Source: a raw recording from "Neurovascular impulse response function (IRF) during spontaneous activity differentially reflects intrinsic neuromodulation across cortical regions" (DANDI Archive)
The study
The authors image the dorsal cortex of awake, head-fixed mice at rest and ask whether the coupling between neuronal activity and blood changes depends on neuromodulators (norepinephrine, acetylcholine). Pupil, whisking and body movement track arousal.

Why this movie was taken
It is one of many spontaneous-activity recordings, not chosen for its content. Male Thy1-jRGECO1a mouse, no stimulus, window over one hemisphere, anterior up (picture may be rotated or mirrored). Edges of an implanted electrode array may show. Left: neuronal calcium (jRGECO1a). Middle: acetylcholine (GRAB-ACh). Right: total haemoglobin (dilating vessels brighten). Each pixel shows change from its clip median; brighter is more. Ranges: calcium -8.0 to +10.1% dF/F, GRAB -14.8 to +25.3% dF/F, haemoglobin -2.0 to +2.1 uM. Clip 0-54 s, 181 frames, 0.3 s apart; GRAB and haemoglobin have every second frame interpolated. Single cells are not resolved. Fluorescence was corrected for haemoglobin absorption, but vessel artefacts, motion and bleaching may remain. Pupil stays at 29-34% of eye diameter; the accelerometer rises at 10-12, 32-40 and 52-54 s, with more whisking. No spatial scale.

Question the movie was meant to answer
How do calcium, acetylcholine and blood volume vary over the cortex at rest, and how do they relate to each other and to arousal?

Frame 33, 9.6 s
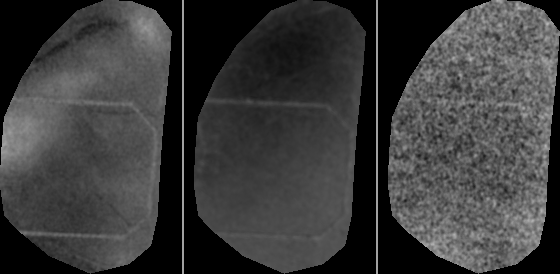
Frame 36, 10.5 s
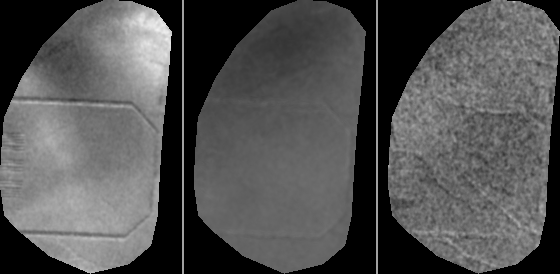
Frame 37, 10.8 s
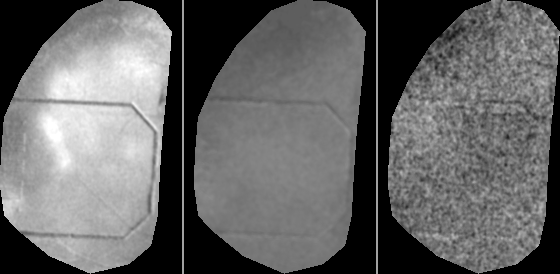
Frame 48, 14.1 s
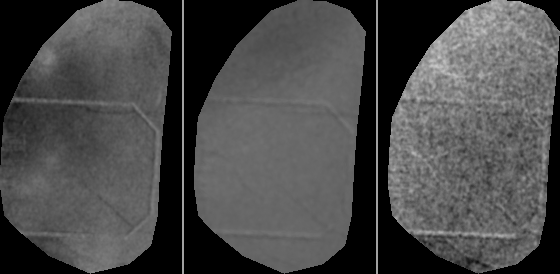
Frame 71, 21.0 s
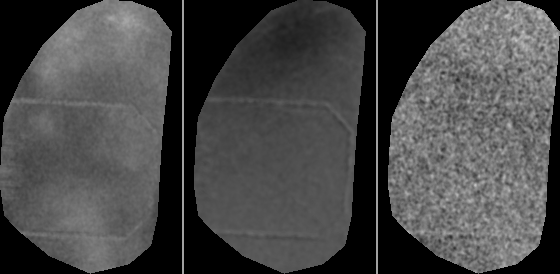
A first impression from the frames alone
The front-to-back acetylcholine gradient reverses across the long movement bout and stays reversed. Seen: frontal GRAB is the lowest region from about 8.4 to 33 s. It overtakes posterior cortex near the 34-36 s peak, is briefly lower again around 39-41 s, then is highest from about 42 s to the end, through quiet periods and the third bout. Known: basal forebrain groups project to partly separate cortical territories. Inference: a sustained bout may reset the balance between frontal and posterior cholinergic projections, a history effect lasting more than 10 s. A larger frontal gain explains part of it, but the sign differs before and after the bout at similar overall tone. Slow bleaching or uneven haemoglobin correction could add to it, but neither easily reverses sign within seconds.

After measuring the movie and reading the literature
Frontal acetylcholine signal drifts apart from posterior
In one clip from one resting mouse, an acetylcholine sensor in frontal cortex was relatively high, then low, then high again compared with posterior cortex over 54 seconds, and there is no good evidence that a movement bout caused the last switch.

What could not be tested comes first. No mutant sensor, cholinergic axon imaging or full run was available, so calling this acetylcholine is inference. A test allowing a break anywhere gave p 0.82: the front-back difference may simply wander slowly.

The first reader's observation is real in this one clip. The sensor is dominated by a hemisphere-wide signal (PC1, 90%). A smooth frontal-versus-rest mode (PC2, 9%) rides on it, with nearly the same map in the mouse's other movie (r 0.99, but 1.6% of variance there). Frontal minus posterior GRAB averaged -7.8% at 18-32 s and +8.6% at 45-52 s; two posterior regions differ by 0.8% SD. At the same posterior level (-5 to -1%) the front is offset by -6.6 before and +8.8 after. Gain, curvature and trend do not remove this; lateral motion plus total haemoglobin explain 7%. An electrode-edge component that followed the mode was reproduced without motion. Values are relative to each pixel's clip median: the change over time is real, but where it crosses zero depends on the excerpt.

The bout interpretation is not supported. The front was already relatively high at 0-7.5 s and lost that position at 7.2-9.0 s, when posterior signal rose by 7.0 and the front stayed flat, without raised accelerometer. It jumped at the long-bout onset but was back below posterior by 40 s. The lasting high state began with a step at 41.4-42.6 s, when the accelerometer was near rest and whisking modest. In the reader's favour, 3 of 5 large steps here fall in bouts, and the residual is -9.1 before and +8.1 after the long bout. But in the other same-mouse movie 0 of 3 steps do, and only 1 of 3 bouts with a measurable aftermath leaves a lasting positive shift. The p 0.009 for before against after used windows chosen after seeing the data. A leaky-history model fits this clip, but not its surrogates or the other movie.

The best reading is a slow, partly independent frontal component, probably cholinergic, in one mouse. A local 470 nm artefact remains possible. 0 of 5 other movies show the sustained reversal, and the frontolateral mode in 2 of 3 other-mouse ACh movies is weak.

The nearest paper opened, PMC10238096, already reports heterogeneous cholinergic activity beside a global state signal. PMC13251989 reports larger prefrontal release with facial movement. Lohani et al., probably closer, could not be opened, nor could the source paper be found. What is left as new is a single example.

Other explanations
1. Bout-triggered reset (the reader's). For: before/after difference 14.2, phase-randomised p 0.009 and circular shift p 0.03, and the one long bout with an aftermath is followed by a positive shift. Against: windows were chosen after seeing the data, and with a free break p is 0.82; the front was already positive at 0-7.5 s; it was below posterior again at 39-41 s; 1 of 3 bouts shows a lasting positive shift. About 10%.
2. Slower decay or leaky integration in frontal cortex. For: a 20-40 s leaky posterior term raises R2 from 0.58 to 0.81-0.85, time-reversed at most 0.60. Against: surrogate p 0.11, and it adds almost nothing in the other movie (0.923 to 0.927, reversed 0.933). About 20%, overlapping with the best explanation.
3. Regional gain alone. Rejected in this clip, but gain 1.73 explains 92% of frontal variance in the other same-mouse movie, so the independent part is small there. Under 3% here.
4. Bleaching or linear trend. A trend leaves -4.6 before and +4.8 after and the course is not monotonic. Under 5%.
5. Haemoglobin, calcium crosstalk or lateral motion. They explain little, but only total haemoglobin was available, so a wrong oxy/deoxy correction was not tested. About 5%.
6. Slow local 470 nm artefact (z-tilt, fluid, illumination, autofluorescence) that calcium and HbT might miss. Not excluded without a mutant sensor. About 25%.

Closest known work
Nearest paper opened: PMC10238096 (Collins et al. 2023), read in passages. Same: a global state signal plus heterogeneous cholinergic axon activity that appears independent of measured state, in axons up to 4 mm apart; sustained activity in bouts. Differs: axon calcium, slow decrease of only 1-2 s after movement, no reversing front-back gradient in the passages read. It also warns that apparent decorrelation can be methodological. Left as new: only the example of a smooth frontal-versus-rest sensor offset changing sign over tens of seconds, in one clip.
PMC13251989 (Chambers et al. 2026 preprint), opened in passages. Same: GRAB-ACh, spontaneous whisking, larger release in prefrontal than auditory cortex. Differs: fibre photometry and event averages; no post-bout sign change in the passages read.
PMC11177117 (2024, Boston University; apparently the same group), opened in passages. Four-channel GRAB-ACh3.0/jRGECO1a imaging, little bleaching, per-pixel linear detrending; an M2 time course, no gradient in the passages read.
PMC5289927 (Teles-Grilo Ruivo et al. 2017), opened in passages. Tonic ACh over tens of seconds to minutes, coordinated between prefrontal cortex and hippocampus; no dorsal map.
PMC10661869 (Lohani et al. 2022), tried, not in the open collection. Known here only from its title and Collins's description; it is probably closest and might already show this.

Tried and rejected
Gain, quadratic and linear-trend fits do not remove the sign change.
Leaky history terms fit the main movie but fail the surrogate test and the other movie.
Bout as the break: the best free break lies at 34.2 s with p 0.82, which withdraws the weight I would have given the p 0.009 from chosen windows.
"Steps happen at behavioural events": narrowed, because 5 of 8 steps in two movies fall outside raised-accelerometer bins.
Lateral motion plus HbT explains 7%.
One high-passed electrode-edge component tracked the residual at -0.94, and a regression that included it removed 98% of the residual, which spoke for motion. A simulation without motion, the smooth front-back mode times a fixed edge mask, reproduced it (map r 0.92, time r -0.97), and calcium edge components do not follow it (at most 0.06). I treat it as the same brightness mode; this does not exclude a slow z-tilt confined to 470 nm.
Residuals in other mice are small (SD 0.36-0.78%), and PC2 maps partly follow vessels.
Data handling: subtracting each pixel's clip median sets where zero lies, so "reversal" partly depends on this 54 s excerpt; it cannot create the change over time. Interpolating every second GRAB frame cannot produce offsets lasting 10 s or more. Linear detrending, as described in the related methods paper, adds at most a slow slope. Any other filtering by the authors is unknown.

